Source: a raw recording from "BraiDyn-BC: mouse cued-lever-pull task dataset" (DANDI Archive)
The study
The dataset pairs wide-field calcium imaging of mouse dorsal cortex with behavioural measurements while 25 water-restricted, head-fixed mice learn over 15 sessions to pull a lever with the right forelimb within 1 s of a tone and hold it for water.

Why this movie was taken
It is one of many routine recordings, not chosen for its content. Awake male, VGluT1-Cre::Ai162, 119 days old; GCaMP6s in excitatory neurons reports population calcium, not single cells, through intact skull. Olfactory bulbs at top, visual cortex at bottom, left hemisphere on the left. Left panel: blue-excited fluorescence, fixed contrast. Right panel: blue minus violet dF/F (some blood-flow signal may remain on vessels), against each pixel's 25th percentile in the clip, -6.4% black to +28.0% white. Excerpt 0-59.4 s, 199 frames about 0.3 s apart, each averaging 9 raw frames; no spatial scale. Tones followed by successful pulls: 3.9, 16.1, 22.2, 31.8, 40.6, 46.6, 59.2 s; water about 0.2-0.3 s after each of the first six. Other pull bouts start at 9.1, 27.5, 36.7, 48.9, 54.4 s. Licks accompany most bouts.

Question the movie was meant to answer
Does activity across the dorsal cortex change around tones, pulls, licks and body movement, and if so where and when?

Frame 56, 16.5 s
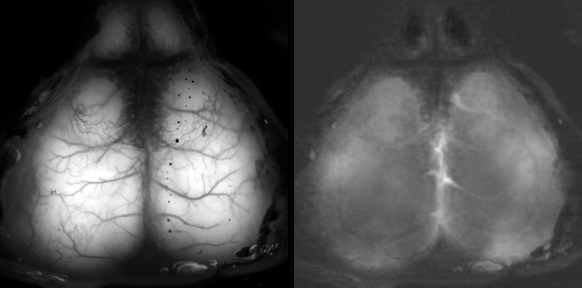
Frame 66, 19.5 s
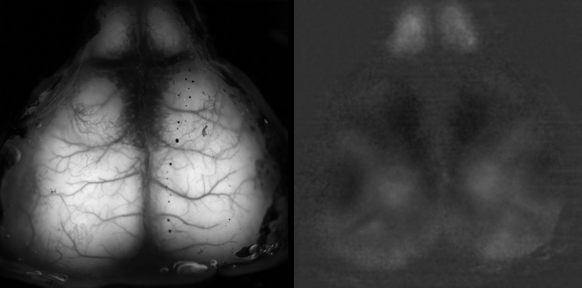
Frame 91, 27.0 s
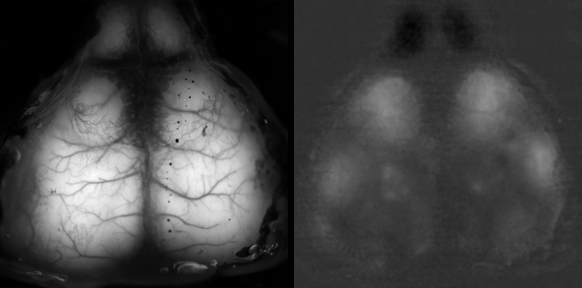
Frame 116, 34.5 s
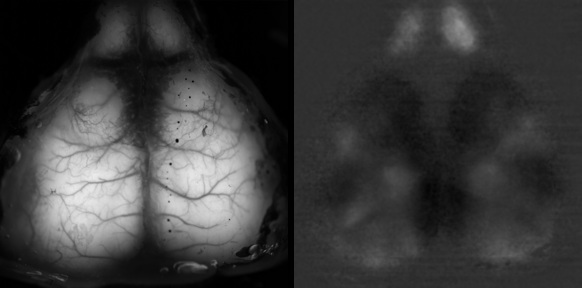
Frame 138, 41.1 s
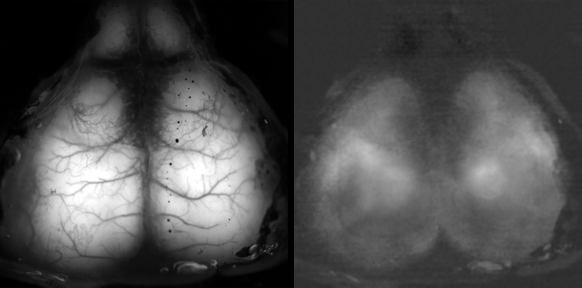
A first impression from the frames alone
Midline vessels flash at toned pulls but not in proportion to body movement. Seen: the sinus and the same tributaries brighten sharply at 16.5, 32.1, 47.1 and 59.4 s, all just after a tone with a pull, and only faintly at the untoned 54.6 s pull. At 49.2 s, with very strong limb activity and a load reading three times average, the flash is nearly absent, so movement size alone does not set it. At 59.4 s no water or lick is recorded. Known: functional hyperaemia usually takes longer than one or two frames to develop. Inference: a brief pressure change from trunk muscle bracing or an orienting response to the tone could squeeze blood from the sinus or move the brain axially, making vessels absorb less. This could be a readout of a tone-specific bodily response that the load sensor misses.

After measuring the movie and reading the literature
Midline brain veins pale briefly as pulls begin
As a mouse starts to pull a lever, the large vein along the midline of its brain often looks paler for a moment, probably because it holds less blood; in this clip this followed every tone-cued pull most strongly, but it also occurs without any tone in other recordings.

Limits first. The tests that would settle the cause could not be run: separate raw blue and violet at 30 Hz, lever speed, and abdominal EMG or pressure. Two results count against the finding as titled. In raw blue, 2 of 5 untoned pulls in this clip also flash. And in two other mice the sinus signal follows the load sensor (#53 r=0.61, #127 r=0.56), so lack of proportion to movement is not general.

What remains is solid. In the main movie the superior sagittal sinus and the ends of its tributaries brighten within about 0.6 s of the tone at 7 of 7 toned pulls, against 0 of 5 untoned pulls in corrected signal; toned steps are larger without overlap (p=0.0025). At 49.2 s, with strong movement, there is none.

Processing did not create it: raw blue rises 24.5% on the sinus and 14.4% beside it at 16.5 s, though the channel subtraction leaves it visible. Averaging nine frames blurs timing to 0.3 s. The excerpt limits tone comparisons to 12 pulls and cuts the last event short. Quiet thresholds rest on few windows, only 6 in the day 4 movie. Lateral shift is negligible, but registration was rigid and vertical brain movement under the skull is not excluded; bright and dark bands in two movies suggest it contributes there.

Across movies, tone is not necessary: #127, at rest without tones, flashes at 9 of 14 pulls in raw blue and #53 at 8 of 9 untoned pulls. Toned pulls are larger in #53 (p=0.036) but not in #63 (0 of 5 toned, 1 of 7 untoned) or the same mouse on day 12 (1 of 2, 1 of 9; poor mask). On day 4, without movement, missed tones pass threshold in 3 of 13 corrected but 0 of 13 raw blue.

The best explanation is less blood in these veins as some movements begin. The brightening is seen; blood loss and pressure are inferred. Estimated violet changes are smaller than blue, about half or a fifth depending on mask, where simple haemoglobin absorption would suggest more.

The nearest opened paper, PMC11931294, reports an early haemoglobin decrease in the same draining veins at locomotion onset, possibly through intracranial pressure. It found no scaling with movement, unlike two mice here. The source-paper passages read do not mention it. New here are the occurrence at lever pulls and a weak lead that cued pulls give larger flashes. Practically, midline pixels in these GCaMP maps keep a movement-locked vascular or mechanical residue.

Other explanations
1) Vertical brain or dura movement as main cause, about 20%. For: bright/dark bands at vessels in #63 and same mouse d12; violet smaller than blue. Against: single centred peak and no lateral shift in the main movie. Skull specks do not test brain motion beneath the skull; rigid registration may hide shifts.
2) Tone-specific orienting or startle response missed by the load cell, about 10%. For: 7/7 vs 0/5 corrected here; 59.4 s precedes recorded water and lick. Against: tone-free in #127, 8/9 untoned in #53, 2/5 untoned in raw blue here; 0/5 toned in #63. Tone is confounded with fast successful pulls.
3) Lick or reward as sole cause: unlikely; flash at 59.4 s lacks both, licked bout at 9.1-12.4 s has no clear flash.
4) Functional hyperaemia: unlikely; too fast and opposite in sign.
5) Midline calcium seen beneath the sinus: unlikely as sole cause; pattern follows veins and 49.2 s, with strong cortical activity, has none. A contribution cannot be excluded.
6) Stimulus-linked light: unlikely; tone-free events and negligible off-brain change.

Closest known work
PMC11931294 (opened) is nearest: 2343 locomotion events in awake head-fixed mice; draining veins of the sagittal sinus and meningeal veins show a fast early HbT decrease, not scaling with locomotion size (p=0.98). Same: veins, inferred direction, early timing. Differs: locomotion not forelimb pulls, spectroscopy not GCaMP residual, no tones; and load does correlate in 2 of our mice. Left as new: the response at lever pulls and a possible larger size at cued pulls. PMC4181491 (opened): dural vessels mostly constrict in locomotion (29 vessels, -11.2%). PMC4764666 (Gao & Drew 2016): not available, known only as described in PMC11931294. Garborg et al. 2025: reference in a check, not read. PMC9191662: abstract opening only; whether it is the Zhang et al. study cited in PMC11931294 for sharp vein constrictions is not verified.

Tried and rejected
A regression on general vessel darkness was weak and mixed with broad activity. Brain-averaged violet estimates in two movies blew up on zero-baseline pixels and were dropped. The anatomical mask works poorly on same-mouse d12. A check gave pictures but no numbers; rerun as a check. My first draft said day 4 gave nothing: the corrected anatomical measure exceeds threshold at 3 of 13 missed tones, raw blue at none. My first violet ratio (a fifth) depends on the mask; it is about a half on the anatomical one.

